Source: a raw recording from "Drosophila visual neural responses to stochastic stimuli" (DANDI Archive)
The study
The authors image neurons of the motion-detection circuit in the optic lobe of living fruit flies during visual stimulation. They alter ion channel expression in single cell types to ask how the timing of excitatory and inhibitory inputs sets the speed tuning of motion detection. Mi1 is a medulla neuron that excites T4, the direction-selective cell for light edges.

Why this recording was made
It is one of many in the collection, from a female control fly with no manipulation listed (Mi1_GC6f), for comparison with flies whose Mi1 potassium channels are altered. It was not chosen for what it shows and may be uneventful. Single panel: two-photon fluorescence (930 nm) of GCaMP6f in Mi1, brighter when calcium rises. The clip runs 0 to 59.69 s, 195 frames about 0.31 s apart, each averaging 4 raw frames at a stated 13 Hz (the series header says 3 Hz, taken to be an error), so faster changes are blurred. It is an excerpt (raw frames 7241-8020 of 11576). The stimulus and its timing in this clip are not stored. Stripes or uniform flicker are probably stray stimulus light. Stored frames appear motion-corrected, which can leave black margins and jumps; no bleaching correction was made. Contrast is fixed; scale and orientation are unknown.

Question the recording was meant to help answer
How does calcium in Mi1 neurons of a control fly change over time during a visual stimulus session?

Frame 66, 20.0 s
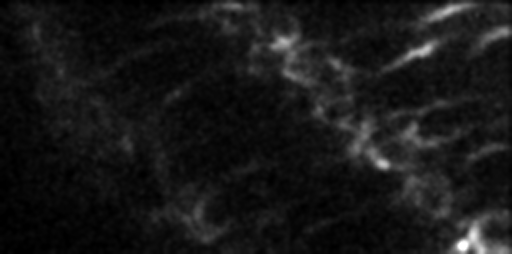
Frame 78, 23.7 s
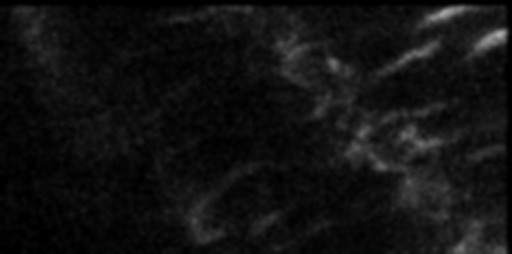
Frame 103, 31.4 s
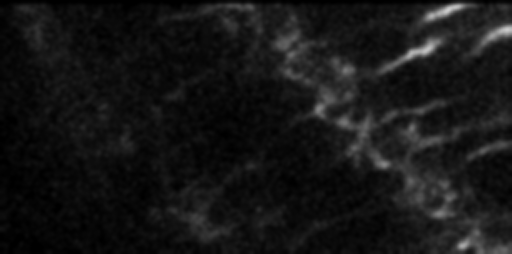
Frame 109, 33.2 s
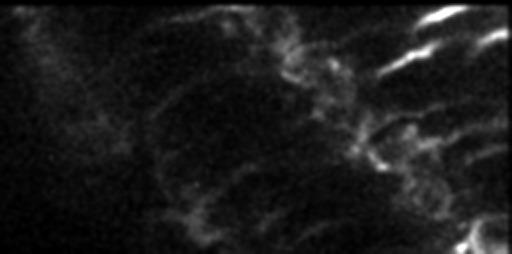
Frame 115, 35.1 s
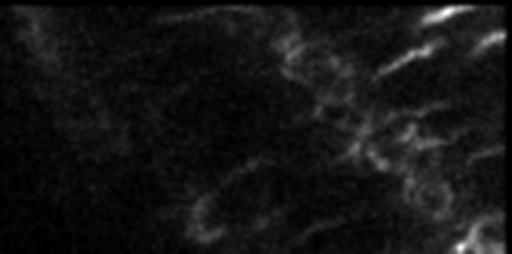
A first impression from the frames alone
Strong column-limited calcium events fall in the half of the cycle when the array is otherwise quiet. Seen: the cluster at 14.8-16.9 and 27.4-29.5 s, the ring with its trunk at 18.8-19.1 s, and the knots at 27.1 and 48.3 s all brighten about 5-10 s after a shared onset, while most arbors are dim. Some reach or exceed their level in the shared rises. Inference: if this half of the cycle is a blank or static screen, these are not ordinary responses to the common drive. Ongoing photoreceptor or lamina fluctuations, rebound from inhibition, or retinal movement over a static scene could each depolarize single columns. Local stimulus contrast remains an equally simple explanation.

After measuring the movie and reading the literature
Single fly visual neurons flare between shared responses
In 3 of 6 quiet intervals between responses shared by the whole array, one small group of Mi1 branches in a fly's eye circuit lit up by itself or nearly so, four times in all, and a second control fly shows the same, but what the fly was seeing then is unknown.

The test that would settle the cause, a stimulus log or recording in constant light, is not available. What follows establishes the events, not their origin.

Mi1 cells repeat once per column and pass light increments to T4. In this clip nearly all brighten together about every ten seconds, then dim. Five seconds on and five off fits well (r 0.77, other periods at most 0.33), and a similar cycle in other flies makes it probably screen-driven. That the dim half is a blank screen is inferred.

The first reader's observation holds, with limits. In 3 of 6 dim intervals, 4 local flares occur: the lower-right cluster at 16.9 and 27.4-29.8 s, the ring with its trunk at 18.8-19.1 s, and the mid-band knots at 48.3 s. The trunk reaches 55 against an on-block maximum of 40; the cluster and right knot stay below their usual on-block range by rise size. At 48.3 s the ring and trunk also rise by almost half their range, so three of four flares are clearly solitary. The 27.1 s knot flare is small, and the cluster flare at 14.8 s sits on a block boundary. Movement and clipping do not explain the flares. Averaging four raw frames and one-pixel smoothing blur time and space but cannot make one arbor flare while its neighbours stay dim; there is no projection. The excerpt is 780 of 11,576 raw frames, so no rate can be given.

A second control fly shows 6 such episodes. In three of them a Mi1 cell, two cells in all, lights from inner terminal to mid-layer knots; parts of a cell correlate at 0.82-0.96 and the two cells at -0.06 to 0.17. Two other clips with usable signals, including another recording from the first fly, show none, and two clips are uninformative.

I favour ongoing single-column activity (about 45%) over a local stimulus (about 33%). Two results count against it. All ten episodes come 7.0-9.2 s after block onset, although 5.6-9.4 s was searched. And in the four seconds of session time shared by the two flies, a cell in one and a small knot rise in the other coincide. Both would fit something on the screen, or recovery after the block. Retinal movement, which is known to activate wide-field fly visual neurons (PMC10103069), was not recorded and predicts several columns together; two of four flares here involve no other measured region.

Mi1 flash responses are described (PMC13211874). I found no report of solitary Mi1 events, but the source paper could not be opened, so novelty is provisional.

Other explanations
1. Local stimulus contrast in the low half: about 33%. For: the stimulus is unknown; late clustering within the off window; the one coincidence in session time. Against: wide bars or edges should drive rows of columns; the trunk's off-window max/min per cycle is 1.42, 5.57, 1.93, 1.46, 1.85, 1.51, so the large event occurs in 1 of 6 cycles, although a stochastic pattern need not repeat.

2. Retinal movement over a static scene: about 10%. For: spontaneous retinal movements activate fly visual neurons (PMC10103069); ring and trunk rise with the knots at 48.3 s, and knots with cluster at about 27.1-27.4 s. Against: 2 of 4 episodes involve no other measured region (16.9 and 18.8 s). Retinal movement was not recorded.

3. Rebound or recovery after the block: about 9%. For: the episodes begin about 2 s or more after block end, as if released from suppression, and the 14.8 s flare sits on the offset. Against: only one or two groups take part, in 3 of 6 windows.

4. Movement, focus, clipping or processing artefact: about 2%. Against: checks.

5. A few damaged or overexpressing cells: about 1%. Against: these arbors also follow the shared cycle.

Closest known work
Nearest: PMC10103069 (passages opened). Same: fly visual neurons activated without a change on the screen, by spontaneous retinal saccades. Differs: electrophysiology of wide-field lobula plate cells. Left as new: large solitary whole-arbor Mi1 calcium events, if the screen was constant.

PMC13211874 (passages opened). Same: Mi1 GCaMP6f two-photon imaging of flash responses and noise-bar receptive fields. Differs: evoked averages; no solitary events in the passages read.

PMC10882054 (passages opened). Same: differences between columns of one cell type. Differs: Tm9 wiring, not events in time.

PMC7485980 (passages opened). Same: columnar neuron GCaMP6f under constant light. Differs: L2, slow serotonin-driven rises.

PMC6079023 (passage opened). Mi1 calcium, but optogenetic inhibition for indicator testing; nothing found there on spontaneous Mi1 events.

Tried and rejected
- A coarse tile detector mostly found unequal shared onsets; replaced by off-window detection.
- The 0.25 threshold was rejected because it also fires in the unresponsive clip.
- A one-frame hit at 45.5 s in the main clip has no compact blob and falls in the block's decay; not counted.
- The automatic block phase for rec_15983121 was not trusted; a phase set by eye also gave no episodes.
- Stray light in a dark corner followed tissue fluorescence (r 0.67), so it could not date the stimulus.
- No claim that ShDN cells lack these events: one clip.
- Not run: raw 13 Hz traces, full-session counts, darkness, retinal tracking; none available.

